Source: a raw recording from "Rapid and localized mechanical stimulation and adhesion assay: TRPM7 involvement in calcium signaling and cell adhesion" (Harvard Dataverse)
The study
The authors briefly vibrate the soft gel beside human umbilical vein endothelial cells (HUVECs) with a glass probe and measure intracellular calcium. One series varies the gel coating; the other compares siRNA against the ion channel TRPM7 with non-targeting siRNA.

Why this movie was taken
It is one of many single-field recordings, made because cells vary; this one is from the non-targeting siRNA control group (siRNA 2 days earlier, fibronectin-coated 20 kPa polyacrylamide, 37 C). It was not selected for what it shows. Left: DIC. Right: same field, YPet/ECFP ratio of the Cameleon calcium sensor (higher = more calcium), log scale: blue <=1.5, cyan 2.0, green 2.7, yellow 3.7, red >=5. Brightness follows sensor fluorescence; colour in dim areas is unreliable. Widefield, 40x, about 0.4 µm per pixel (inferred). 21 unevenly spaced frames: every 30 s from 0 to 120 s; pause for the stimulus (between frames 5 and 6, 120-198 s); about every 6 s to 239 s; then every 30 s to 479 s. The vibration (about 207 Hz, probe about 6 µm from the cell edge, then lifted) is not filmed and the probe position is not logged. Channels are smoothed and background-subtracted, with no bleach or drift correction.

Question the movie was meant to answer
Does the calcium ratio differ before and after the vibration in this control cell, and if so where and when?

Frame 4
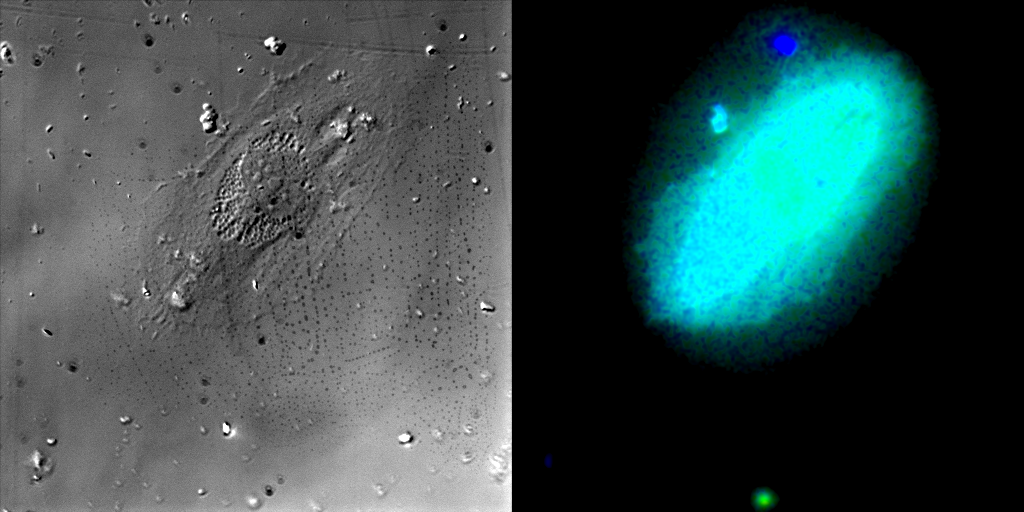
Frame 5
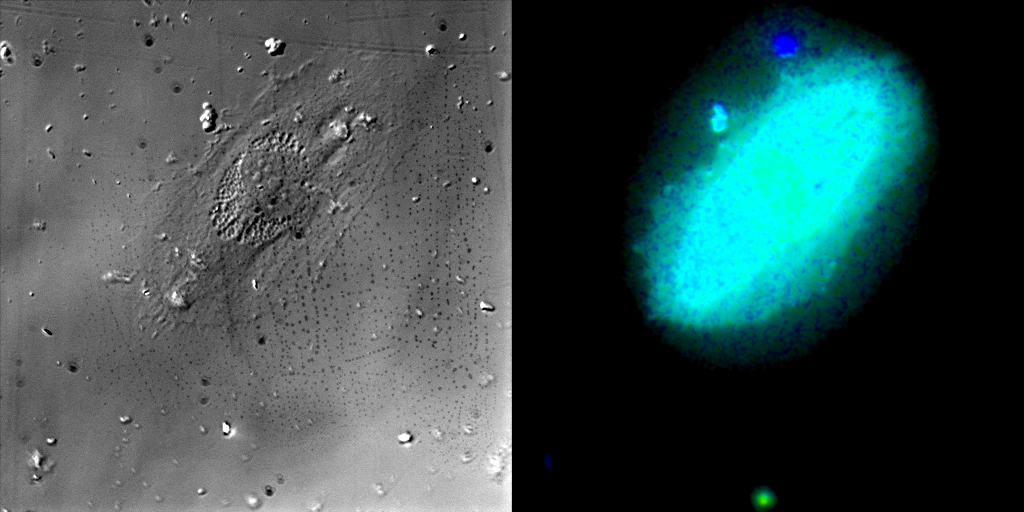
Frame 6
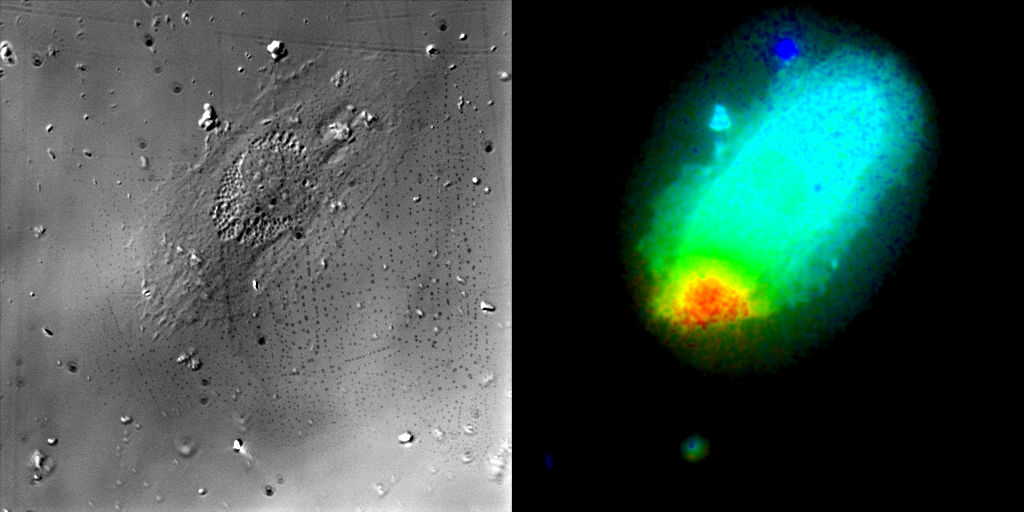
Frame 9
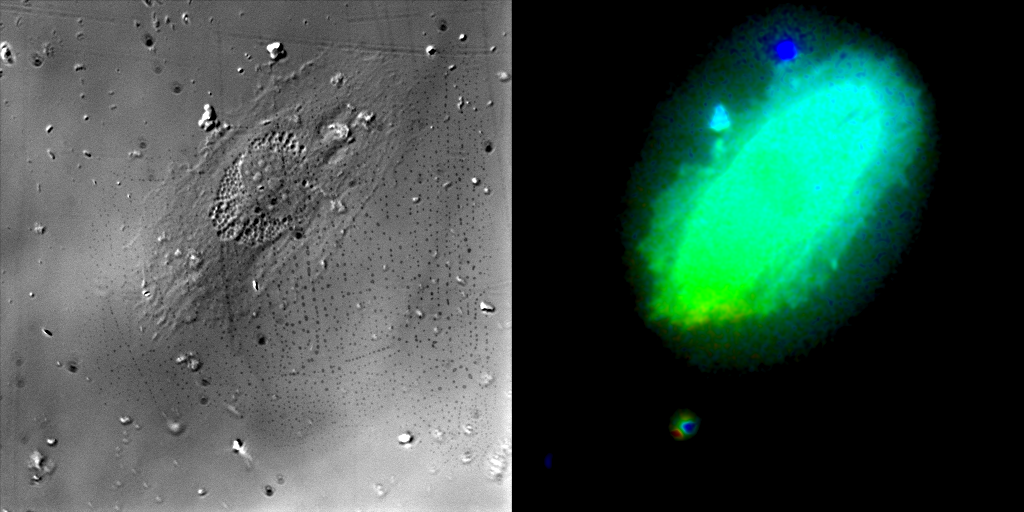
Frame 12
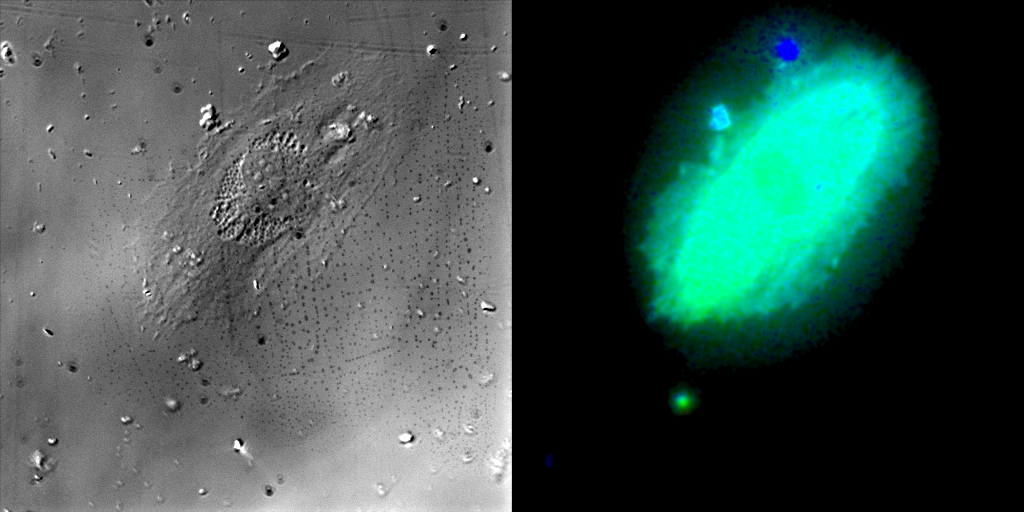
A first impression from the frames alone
The calcium gradient is too steep and short-lived to be old: the source was active shortly before filming resumed, possibly at probe lift-off. Seen: the first post-gap frame (about 198 s on the stated schedule) has a compact high-ratio dome at the lower end (about 4.2). Over the next ~17 s it falls to about 2.8 and the gradient flattens toward the nucleus. Established: cytosolic calcium is buffered, diffuses and is pumped away. Inference: because the dome collapses within 10-20 s once filmed, it could hardly have survived most of the 78 s gap without a continuing source. Either entry or release continued until about 198-204 s, or it began late in the gap. The late trigger could be the probe lifting off the gel, not the vibration. The notes describe a recent source but do not separate these two mechanical events.

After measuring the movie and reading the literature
Calcium gradient dates the stimulus to moments before filming
In this one blood-vessel cell a steep calcium patch fades and spreads so fast that its source probably stopped seconds before or just after filming resumed, as the published protocol implies; whether lifting or vibrating the probe caused it could not be tested.

First, what cannot be tested: no control separates lowering, vibrating and lifting the probe, and the stimulus is not filmed. The trigger in this cell is therefore unknown from the movie.

What is seen is solid, in one cell and one stimulus. After the gap the lower end carries a steep calcium dome: the local ratio goes from 2.03 to 4.32, then to 3.83, 3.18 and 2.88 within 17 s, while the gradient flattens toward the nucleus and the far end stays near 2.0. Clipping and drift do not explain it; smoothing and widefield averaging blur it but would not create it.

How old can it be? A diffusion-and-linear-loss model inside the cell outline puts a single brief pulse best in the last 10-15 s of the gap; older pulses fit progressively worse (0.045 unexplained at 1 s, 0.055 at 15 s, 0.075 at 60 s; bootstrap 0.002 or less from 15 s on). A longer source ending within about 4 s after resumption fits slightly better, and its start cannot be dated. Three results weaken this. The differences are small. Faster-than-linear removal lowers the fitted diffusion and would allow a pulse 15-30 s old, though it fits worse. And the same preference for late pulses appears in a second cell where the model fails, leaving 55% unexplained.

Across the other movies, 2 of 5 show a steep local patch that decays after resumption; in one it still rises for 9 s. The other three show a sustained global rise, no acute rise, or a signal too weak to judge. So a recent source is not a rule for the dataset.

A recent source is what the published protocol predicts: imaging resumed immediately after the vibration was triggered and the probe lifted, and a local transient near the tip is described. Lift-off gains no support. The authors report no significant signal with slow motion or manual stretch, but as data not shown, so it is unlikely, not excluded.

The gap also moved material: a clump over the dome site vanished and a similar one appears about 25 um outside the cell. Contact or a sealed wound could have contributed. Yet local DIC change rises at the gap in 6 of 6 movies, including one without an acute rise, so it is not specific.

The remaining addition to PMC4422584 is a model-based end time for one cell's source. A lift-only control would settle the trigger.

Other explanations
(1) Lift-off opened the channels: about 5%. For: last mechanical event in the gap. Against: 0.5-1 Hz motion of the equipment gave no significant signal and manual stretch of equal magnitude gave none in the 2011 paper, both 'data not shown'; the 2011 Methods mention no lift before imaging, yet cells responded. That absence of mention is weak evidence. (2) Contact, drag or fluid surge at the cell end, with stretch or a self-sealing membrane wound, as a contributor (overlaps the main explanation): about 15%. For: a clump over the dome site in frames 1-5, ~19 px (~8 um) from the dome centroid, is absent in frame 6, and a similar clump lies ~60 px (~25 um) outside the cell; a particle patch shifts by (16.6, 11.0) px. Against: the near-field DIC change rises at the gap in 6 of 6 movies, including other2 with no acute calcium rise and other5 with a weak one, so moved material is not specific to responders; that the two clumps are the same object is inferred. (3) Brief pulse more than 30 s before frame 6: about 8%. (4) Source active from early in the gap until about 198-202 s: about 10%; fits as well as or better than a late pulse. (5) Artefact of drift, focus, clipping or processing: under 2%.

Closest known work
PMC4422584 (opened; nearest): same experiment, same local transient and the same statement of a stimulus just before imaging. Left over here: only a model estimate, in one cell, of when the source ended. PMC3203865 (opened): same group, ~140 Hz vibration in HUVEC; local responses in 20%, global in 80%, abolished by EGTA in most cells; no response to manual stretch; no back-dating found in the parts read. PMC1885971 (passages opened): diffusion-extrusion-sequestration fits of a timed calcium influx in snail neurones, D about 90 um2/s; similar model, different cell. PMC4197445 (abstract only): wounding gives a transient calcium rise in Dictyostelium; bears on the contact rival. Searches 25, 30 and 32 returned nothing on calcium rise at probe withdrawal; that is a limited search.

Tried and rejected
Drift, focus and clipping: rejected. Total signal as proof of entry after frame 6: rejected; raw excess rises 12% into frame 7, but after sensor linearisation it is 0.86-1.02 of frame 6. Dating the onset: rejected; sources starting at 122-196 s and ending at 198 s fit about equally (0.037-0.043). Synthetic controls: a late sharp pulse is separated from early ones (0.0012 against 0.07), but for pulses at 180 or 150 s the later dates are barely penalised. Nonlinear removal lowers D and widens the window. My first draft said other movies respond without moved material; a check contradicts that and it is withdrawn. I also narrowed the earlier 10 s window and 85% to about 15 s and 75%.

